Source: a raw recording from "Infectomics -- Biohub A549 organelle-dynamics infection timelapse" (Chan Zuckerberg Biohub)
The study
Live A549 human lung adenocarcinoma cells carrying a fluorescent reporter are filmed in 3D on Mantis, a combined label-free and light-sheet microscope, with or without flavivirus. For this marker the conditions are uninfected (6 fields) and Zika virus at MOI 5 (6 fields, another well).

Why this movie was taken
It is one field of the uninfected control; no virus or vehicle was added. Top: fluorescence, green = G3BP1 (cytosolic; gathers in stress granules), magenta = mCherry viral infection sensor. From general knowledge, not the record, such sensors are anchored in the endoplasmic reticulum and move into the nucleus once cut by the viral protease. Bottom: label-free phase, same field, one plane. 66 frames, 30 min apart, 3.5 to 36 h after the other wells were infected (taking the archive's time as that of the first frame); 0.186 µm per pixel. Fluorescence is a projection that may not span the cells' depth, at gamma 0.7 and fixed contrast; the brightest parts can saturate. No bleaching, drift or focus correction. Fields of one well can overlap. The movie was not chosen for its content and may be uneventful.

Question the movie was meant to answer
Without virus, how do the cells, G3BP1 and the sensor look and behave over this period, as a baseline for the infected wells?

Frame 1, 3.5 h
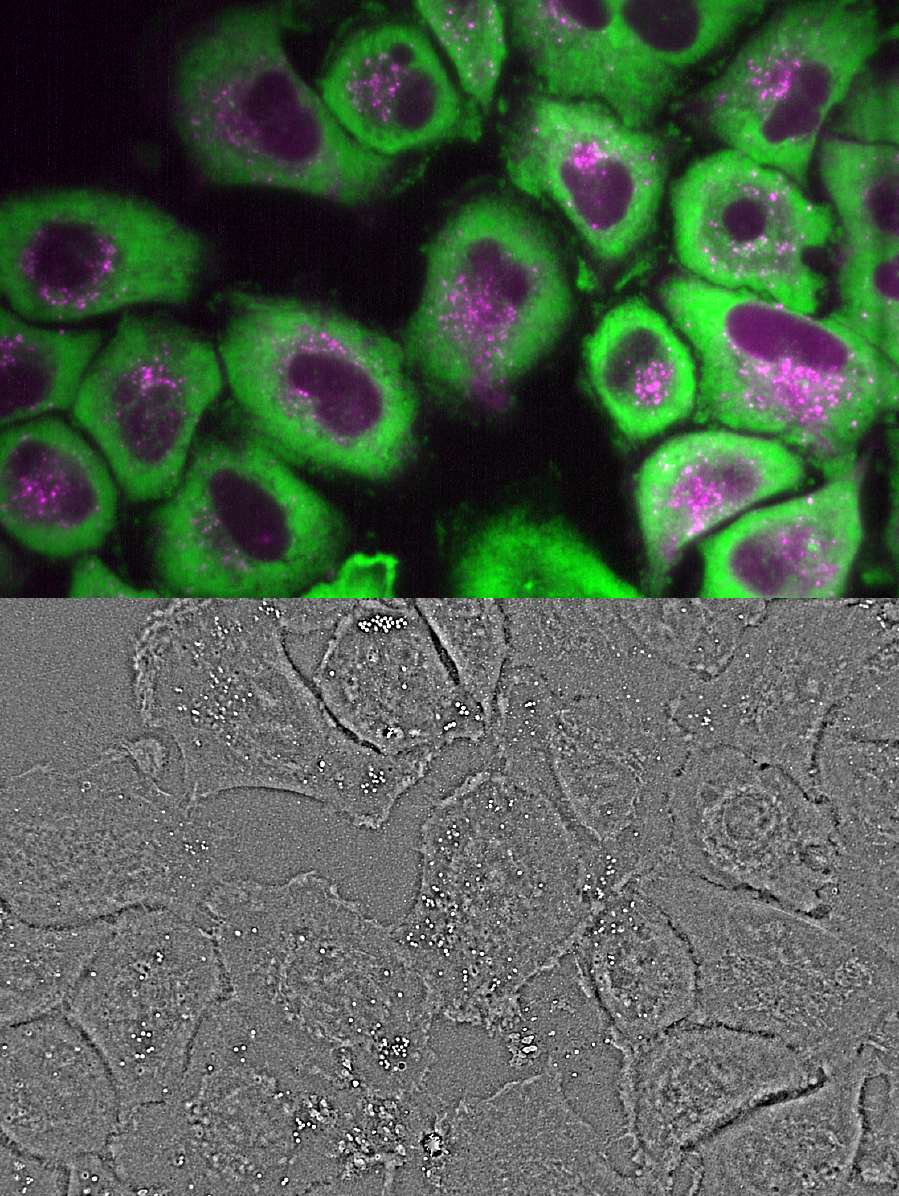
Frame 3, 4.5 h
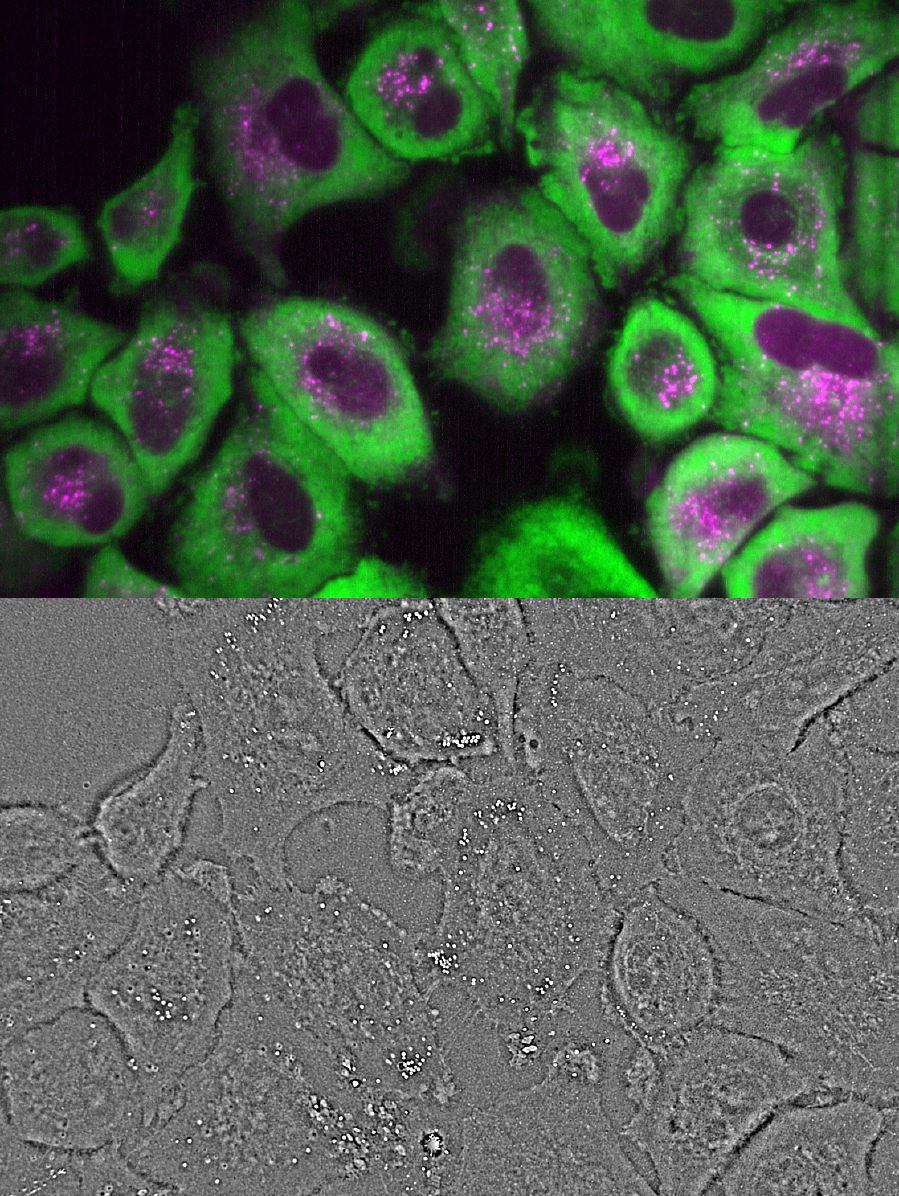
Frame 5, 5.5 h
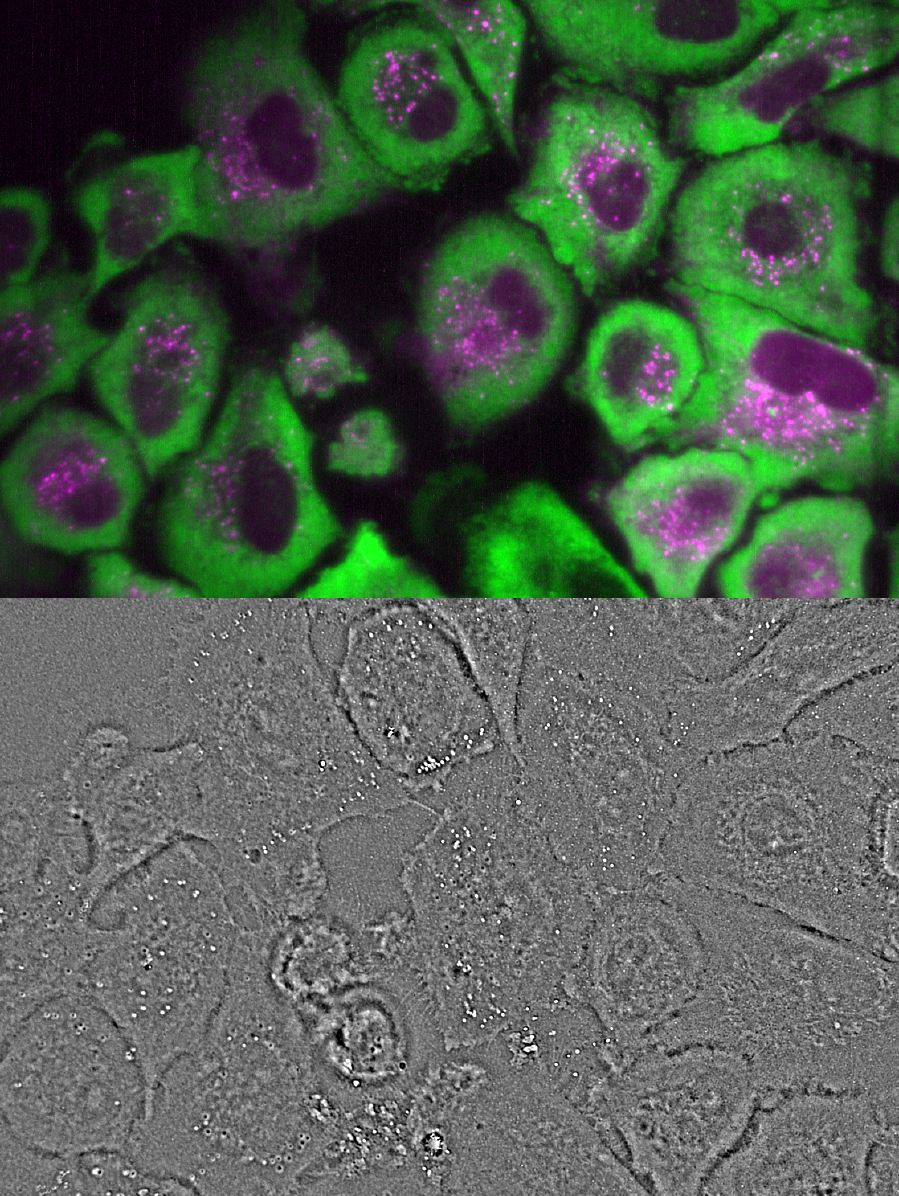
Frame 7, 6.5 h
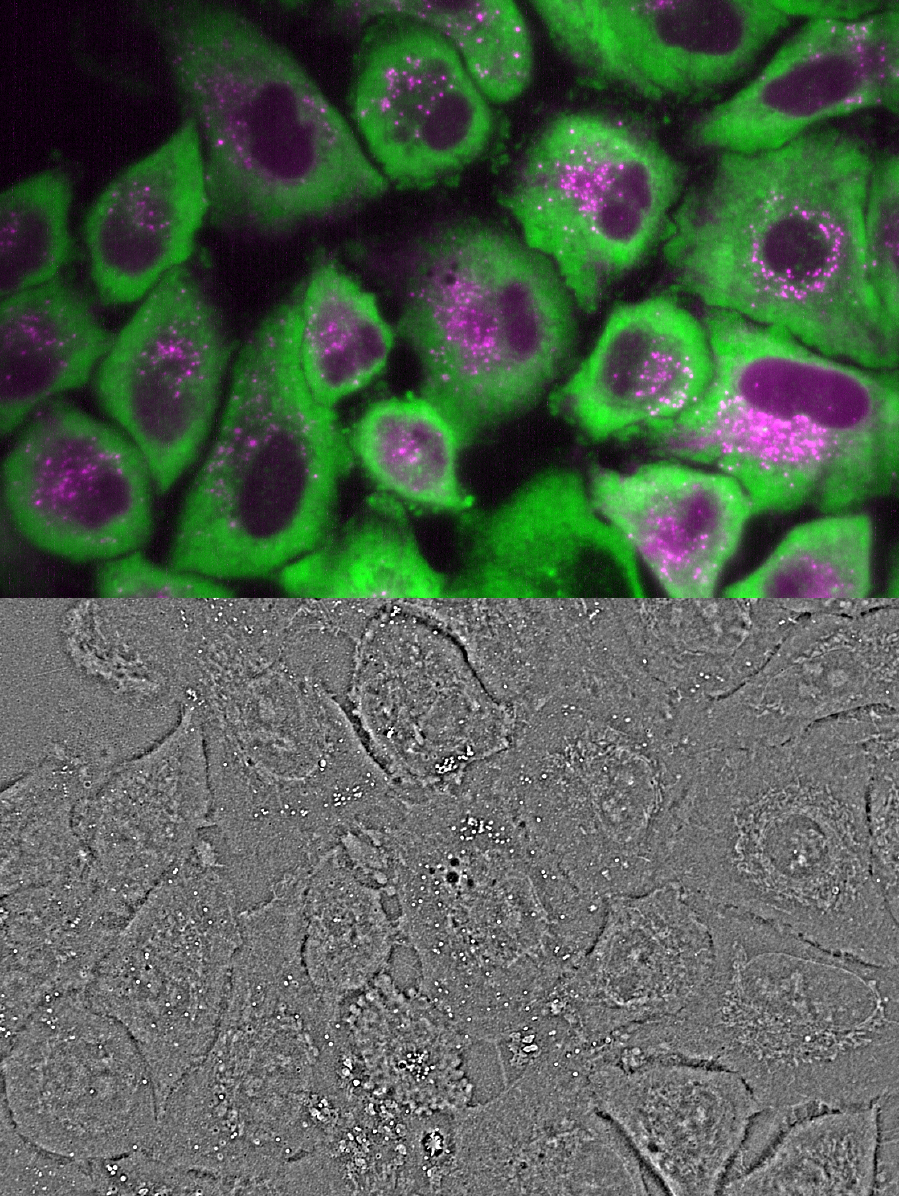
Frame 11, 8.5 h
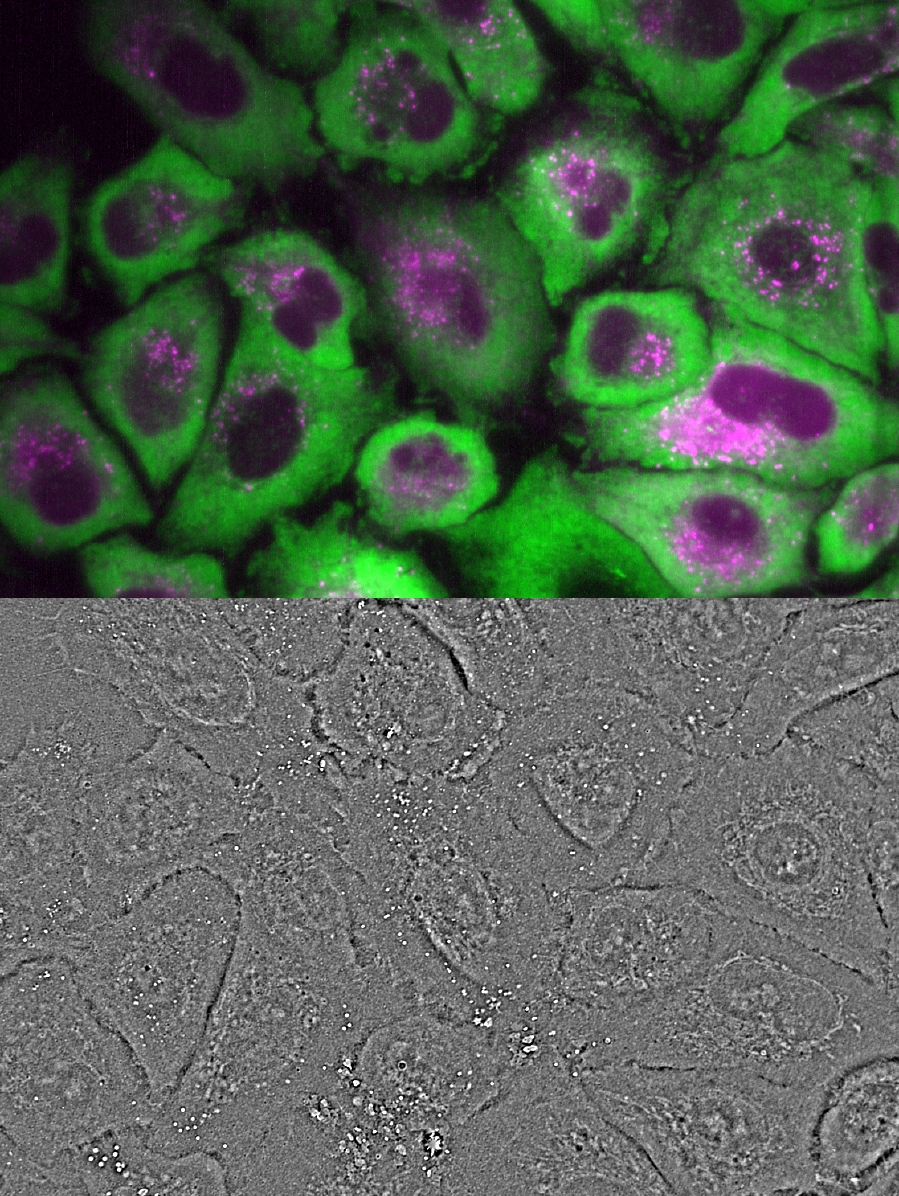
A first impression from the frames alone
Nuclear mCherry without virus persists across one lineage and returns after mitosis. Seen: the mother's nucleus is evenly mCherry-hazy from 3.5 h. Both daughters' sharply outlined nuclei are hazy again by 13.5 h and stay so to 36 h, while most nuclei remain dim. The haze precedes division, so mitotic trapping cannot have started it. Inference: a highly expressed ER-tethered sensor may leave a fraction untethered, may be cut by a host protease, or may release mCherry from the dense puncta. A set-point inherited by both daughters would mean the sensor has a lineage-specific false-positive floor.

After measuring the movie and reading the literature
Uninfected nuclei glow roughly with sensor level
A bright uninfected cell and its two daughters have red nuclei, but so do most uninfected cells in this well, roughly in proportion to how much infection sensor they carry, so there is no sign of a special inherited trait in this one family.

What cannot be settled comes first: there are no z-sections, blots or cleavage-dead sensor, so where the nuclear red comes from is untested, and one lineage cannot test inheritance.

Seen. The sensor should sit on the endoplasmic reticulum until a viral protease cuts it (general knowledge; the record gives no design). In one bright uninfected cell the nucleus is evenly hazy from 3.5 h. It divides at 12.0-12.5 h, and both daughter nuclei are hazy by 13.0 h and stay so to 36 h. Cores measured away from puncta already read 0.30 and 0.24 at 13.0 h, near the mother's 0.245. In this lineage it is not glare: on the side away from the puncta the signal steps up at the nuclear edge and stays flat for 4 um. Nor is it cytoplasm above the nucleus, since G3BP1 there is about a tenth of its cytoplasmic level.

The claim that the lineage stands apart is not supported. Haze is detectable in 288 of 307 nuclear measurements in four fields of one well. At frame 1, 19 of 40 other nuclei have a nucleus-to-perinuclear ratio at least as high as the mother's; at frame 66, 24 and 20 of 61 match or exceed the daughters'. What is unusual is brightness: 1 of 40, and 2-3 of 61, have brighter nuclei. Nuclear and perinuclear sensor rise together in all four fields.

Against my reading: the lineage is always slightly above the fitted line (0.05-0.95 SD). With the ring median as denominator it sits at the 73rd-87th percentile in 6 of 9 measurements. Scaling is loose (residual SD 0.42 ln units), and 19 of 307 measurements show no haze. A small lineage excess therefore remains possible.

The source is mixed evidence. Rim is no brighter than interior in 133 of 302 nuclei but over 1.3-fold brighter in 61, and the interior exceeds its median surroundings in only 147. Nuclear envelope flattened by the projection could supply part or, in some cells, most of the haze. In this lineage a nucleoplasmic pool is likelier (inferred).

The measurement does detect real translocation: ratio above 2.5 in 34% of 119 measurements in two Zika fields from 18 h, against 1.3% of 307 uninfected.

Nearest paper opened: FlavER (PMC9640912), which divides nuclear by ER signal because of non-specific nuclear fluorescence. What remains new is modest: expression scaling in this cell line and prompt return after one division. It is a reason to normalise, and otherwise ordinary.

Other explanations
1. Lineage-specific inherited set-point (about 8%). For: both daughters hazy; residuals always positive; upper-quartile ring-median ratio in 6 of 9. Against: 19 of 40 and 20-24 of 61 other nuclei match or exceed its mean-based ratio. One lineage cannot test inheritance.
2. Nuclear envelope or ER over the nucleus, made into haze by projection (about 30% as main source; compatible with expression scaling). For: rim exceeds interior by >1.3x in 61 of 302 nuclei; interior is brighter than the median surroundings in only 147 of 302; strong rim at frame 43. Against: rim <= interior in 133 of 302, and G3BP1 is 0.11 of cytoplasm in nuclear masks.
3. Glare from perinuclear puncta (about 3% as main cause in this lineage). Against: far-side step and plateau; it matters within 1-2 um of the bright side.
4. Unnoticed infection (<2%). Against: steady from 3.5 h; ratio >2.5 in 1.3% of 307 uninfected measurements vs 34% of 119 in two Zika fields from frame 30.
5. Mitotic trapping: excluded as origin, since haze precedes division.
6. Green bleed-through: excluded, G3BP1 is dark in nuclei.

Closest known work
Nearest: PMC9640912 (opened), FlavER, ER-anchored GFP-NLS flavivirus sensor in U2OS. Same: mock cells filmed and plotted (n = 12); Methods correct for non-specific nuclear signal from the widefield microscope by dividing by the ER signal. Differs: attributed to optics; translocation said not to be observed in mock; no lineage. Left as new: only per-cell scaling of the haze with sensor content in light-sheet A549 data and its return in both daughters by 13.0 h.
PMC11203561 (opened): PLpro-ERNuc, normalised nucleus/cytosol ratio 1.20 at rest, 17.17 with protease; less nuclear background by confocal; no cleavage without protease reported. Different protease and cells.
PMC13399571 (opened): mCherry without known NLS in HeLa nuclei; autophagy and nuclear pores proposed. Untethered protein, not A549.
PMC12336820 (opened): FlavER family with inactive-protease control; passages read give no uninfected background values.
PMC5697845, PMC9318946: search hits only, not opened.

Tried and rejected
G3BP1-hole masks include some poor outlines and a few non-nuclear gaps; these add scatter and may account for some of the 19 measurements with no haze. Tracking lost the daughters in some frames between 21 and 27; early masks included puncta, so frames 20-24 were re-measured in G3BP1-dark cores (components near 0.01 are gaps outside the cells). Envelope rim test was split: 61 of 302 rim-bright, 133 of 302 not. Telophase test uninformative: red at G3BP1-dark chromatin 0.19 and 0.18 vs 0.28 and 0.21 elsewhere. The other hazy dividing cell was not tracked, so it is not counted as a second lineage. Frame 46 (failed fluorescence) skipped; background rises in frames 43-56.
Could processing make it? The projection could turn nuclear envelope into haze, so it bears on the source. It cannot explain the lineage's similarity to other cells. Fixed gamma was inverted; saturation biases puncta, not the nuclei (0.2-0.3). No excerpting: all 66 frames used.

